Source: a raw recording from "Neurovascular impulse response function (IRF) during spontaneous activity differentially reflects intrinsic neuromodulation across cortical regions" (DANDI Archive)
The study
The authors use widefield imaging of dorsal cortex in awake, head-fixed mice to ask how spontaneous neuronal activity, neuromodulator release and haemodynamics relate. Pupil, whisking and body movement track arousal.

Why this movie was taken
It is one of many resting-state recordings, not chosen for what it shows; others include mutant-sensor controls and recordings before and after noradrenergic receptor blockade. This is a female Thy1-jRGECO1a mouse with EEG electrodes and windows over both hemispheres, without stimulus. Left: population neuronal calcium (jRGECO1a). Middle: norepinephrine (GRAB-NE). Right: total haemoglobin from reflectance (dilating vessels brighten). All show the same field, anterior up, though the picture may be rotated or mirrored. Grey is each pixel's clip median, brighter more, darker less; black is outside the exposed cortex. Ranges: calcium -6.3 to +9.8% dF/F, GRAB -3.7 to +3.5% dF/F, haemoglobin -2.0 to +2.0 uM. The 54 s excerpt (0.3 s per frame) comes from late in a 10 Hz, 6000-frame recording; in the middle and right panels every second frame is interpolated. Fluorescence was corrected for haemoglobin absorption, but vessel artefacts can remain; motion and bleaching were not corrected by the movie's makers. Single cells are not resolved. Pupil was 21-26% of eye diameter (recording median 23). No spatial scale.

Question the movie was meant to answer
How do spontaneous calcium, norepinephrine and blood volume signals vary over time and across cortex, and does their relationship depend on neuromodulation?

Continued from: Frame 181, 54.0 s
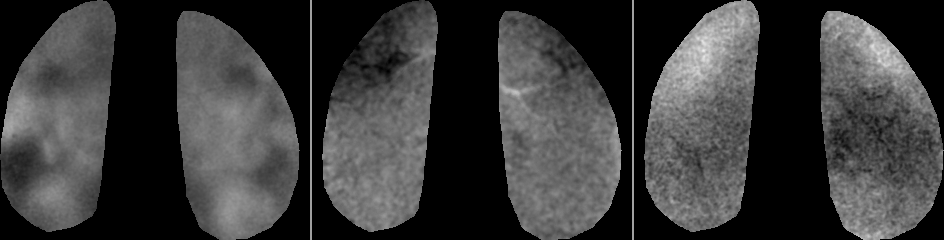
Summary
Excitatory networks, widespread noradrenergic axons and cortical vessels form a coupled system: local firing can dilate arterioles, while norepinephrine can constrict them. Throughout the 54 s, Thy1 neurons alternated between bursts and silence within about a second, usually in matching areas of both hemispheres. Some bursts were one-sided (18.3 s) or passed between hemispheres within about 0.3-0.6 s (23.4-23.7, 29.7-30.3, 47.1-47.4 s), and once, at 22.2 s, the whole cortex was active together. Deep anterior silence followed strong recruitment at 38.4 s.

Blood volume swung with a period of roughly 2-5 s, and GRAB-NE mostly swung the opposite way. Local activity also shaped blood volume: anterolateral firing at 36.9-37.8 s preceded dilation there at 37.8-38.4 s, and renewed anterior firing at 53.1 s preceded the anterior dilation by 54.0 s. Beneath the fast swings, GRAB-NE drifted down with pupil size, from about +0.7% in the first 20 s to -1.2% at 36-48 s, when the animal was still, then partly recovered as it moved. Norepinephrine probably set this slow background, while vessel artefact and movement contaminate GRAB near vessels and over strong dilations.

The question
Partly. The movie shows the variation clearly: calcium is fast and regional, GRAB-NE mostly cortex-wide, and haemoglobin mixes global swings with local patterns. Once the cortex-wide signal is removed, regional calcium leads regional blood volume by about 0.6-1.2 s, a modest relation (r about 0.3) seen again in another recording of this mouse; the cortex-wide signals show no such lead. This fits earlier work that splits cortical haemodynamics into a local component and a global one related to pupil size (PMC4922613). GRAB-NE opposes haemoglobin (r about -0.65), as constriction predicts, but at essentially zero lag, and only sometimes in the expected order (51.6-52.8 s). Mutant-sensor recordings from other mice show no such cortex-wide opposition despite larger blood volume swings, although their vessels flicker similarly, so haemoglobin absorption alone is an unlikely explanation. Yet losses within 0.6 s are fast for norepinephrine clearance, and the borders at 38.4 and 54.0 s look optical. Whether neuromodulation changes the coupling is not answered: pupil range was narrow, and this clip has no blockade.

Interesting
1. Paired anterolateral foci recur at nearly the same two sites, for example at 15.6, 25.2, 36.0, 37.2 and 45.9 s. They may be linked sensorimotor hubs. I am confident of the recurrence, but not of their identity. Sensory mapping, then silencing one side or the callosum, would test whether one drives the other.

2. Bursts move along the lateral margins in both directions: backward at 33.0-33.9 s, forward at 13.5-14.1 and 40.5-40.8 s, with no consistent overall direction. This could be travelling waves or areas recruited in turn; I am confident of the mixed direction, not of the mechanism. Faster imaging, with whisking and EEG aligned, could separate continuous propagation from sequential recruitment and movement-related drive.

3. Anterolateral bursts can leave a clear local dilation (38.4 s), whereas strong lateral bursts leave little imprint (17.4-18.6, 43.8-46.2 s). Regional coupling or vascular reserve may differ, or global constriction may mask it; confidence is low from so few events. Burst-triggered haemoglobin across the full recording, matched for norepinephrine and prior blood volume, then local optogenetic stimulation with and without adrenergic blockade, would test this.

